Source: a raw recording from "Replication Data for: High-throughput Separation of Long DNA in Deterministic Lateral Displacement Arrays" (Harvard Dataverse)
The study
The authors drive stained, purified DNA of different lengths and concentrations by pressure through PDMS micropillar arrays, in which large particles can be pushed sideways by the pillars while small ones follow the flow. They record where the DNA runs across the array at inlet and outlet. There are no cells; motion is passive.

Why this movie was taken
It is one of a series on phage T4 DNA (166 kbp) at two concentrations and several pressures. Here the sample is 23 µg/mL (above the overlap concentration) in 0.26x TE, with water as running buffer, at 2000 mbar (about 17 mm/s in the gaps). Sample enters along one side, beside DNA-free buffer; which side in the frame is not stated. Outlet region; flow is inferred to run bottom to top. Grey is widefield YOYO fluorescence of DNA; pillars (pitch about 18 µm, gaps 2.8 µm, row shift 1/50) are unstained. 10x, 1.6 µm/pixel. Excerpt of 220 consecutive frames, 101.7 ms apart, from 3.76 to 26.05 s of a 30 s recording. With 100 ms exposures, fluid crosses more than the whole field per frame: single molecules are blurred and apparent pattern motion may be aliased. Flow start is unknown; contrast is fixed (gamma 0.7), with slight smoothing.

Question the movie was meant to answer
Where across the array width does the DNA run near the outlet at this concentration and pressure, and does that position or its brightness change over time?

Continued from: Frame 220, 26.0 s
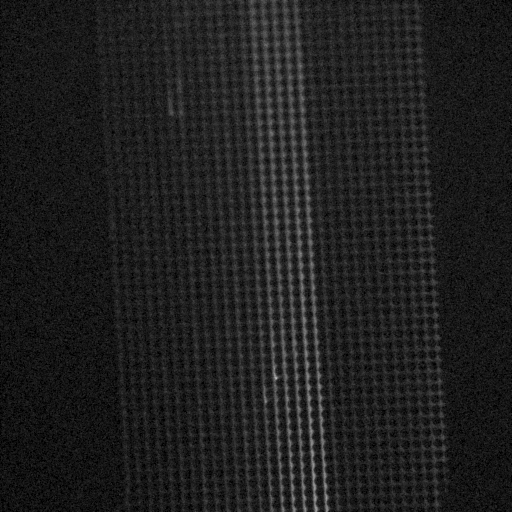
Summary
Pressure drives stained T4 DNA through the pillar gaps, probably as stretched, overlapping coils, in a few lanes that wander and brighten irregularly. At 3.8 s three or four lanes dominate. DNA crowds the between-row spaces near the outlet in bursts, first at 4.4–4.9 s and often 0.4–1 s apart. A larger body enters from the inlet end at 7.5–8.0 s and creeps outletward at about 0.5–1 mm/s, far below the roughly 17 mm/s fluid, leaving by 9.8 s; a smaller one creeps from mid-field at 11.0–11.5 s. Two later inlet-end bodies, at 13.3–13.7 and 16.2–16.8 s, drain instead into the lanes, and outlet crowding follows each (13.9–14.2 and 16.8 s). The last large crowd is at 23.2–23.5 s. The stream spreads to about ten lanes at 22.0 s, then ends as five weak ones at 26.0 s. Lane shifts cross the field in about one exposure, which implies redirection upstream. Crowding suggests local retention, probably by elastic stress; pulsed supply clearly contributes to some bursts, and loose aggregates remain possible.

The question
The movie answers this clearly for position and partly for brightness. The brightest lane lies between about 47% and 69% of the array width from the left wall. It sits just beyond mid-width at 3.8 s, near two-thirds at 5.5 and 21.5–22.0 s, and just left of mid-width at 17.9 and 24.5 s. Brightness surges most at 4.6, 8.0–9.5, 10.5, 13.5–14.1 and 23.4 s and weakens around 7.2, 16.1 and 24.5–26.0 s, without a steady trend; saturated crowds prevent measuring amounts. The pillar columns lean leftward relative to the walls in the flow direction, so bumping should carry DNA left. Between crowds the DNA keeps to its columns within about 0.2 lane over the field, where flow parallel to the walls would slip about 0.9 lane; that resembles bumping locally, but elastic flow could also be deflected, and without the inlet position the overall path is unknown. In recordings of the same sample at 10 and 200 mbar, the main DNA lanes run steadily beside the left wall, so the mid-array wandering goes with high pressure, in single recordings. The lower-concentration recording is at 100 mbar, so concentration cannot be separated here.

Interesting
1. A crowded DNA body creeps at about one twentieth of the fluid speed (7.8–9.8 s). Overlapping coils may collect in slow zones between rows; DNA waves in other pillar arrays come with accumulation in vortices [PMC10603618]. I am confident of the slow motion, but only moderately of the cause; two similar bodies drained instead. Millisecond exposures, lower DNA concentrations at this pressure and neutral tracer beads would separate a wave from an aggregate.

2. DNA repeatedly crowds near the outlet, sometimes offset from the lanes feeding it (20.2, 22.8, 23.1 s). Surges in mid-array often precede outlet surges by 0.1–0.2 s, but bursts about every 0.7 s at 17.5–20.2 s have no matching surge. At 10 and 200 mbar DNA also fills the spaces near this end, persistently, so the position in the device probably matters, perhaps through the array's exit. Imaging several positions simultaneously, with the inlet supply recorded, would test it.

3. DNA stays snagged on pillars despite fast flow: a U throughout, and a strand from 13.6 s that slips one row downstream at about 16.1 s and holds again. The U's arms probably contain several entangled molecules. I am fairly sure they are snagged DNA, less sure of their composition. Flow reversal, DNase and sizing of the collected DNA would test entanglement and shear breakage.

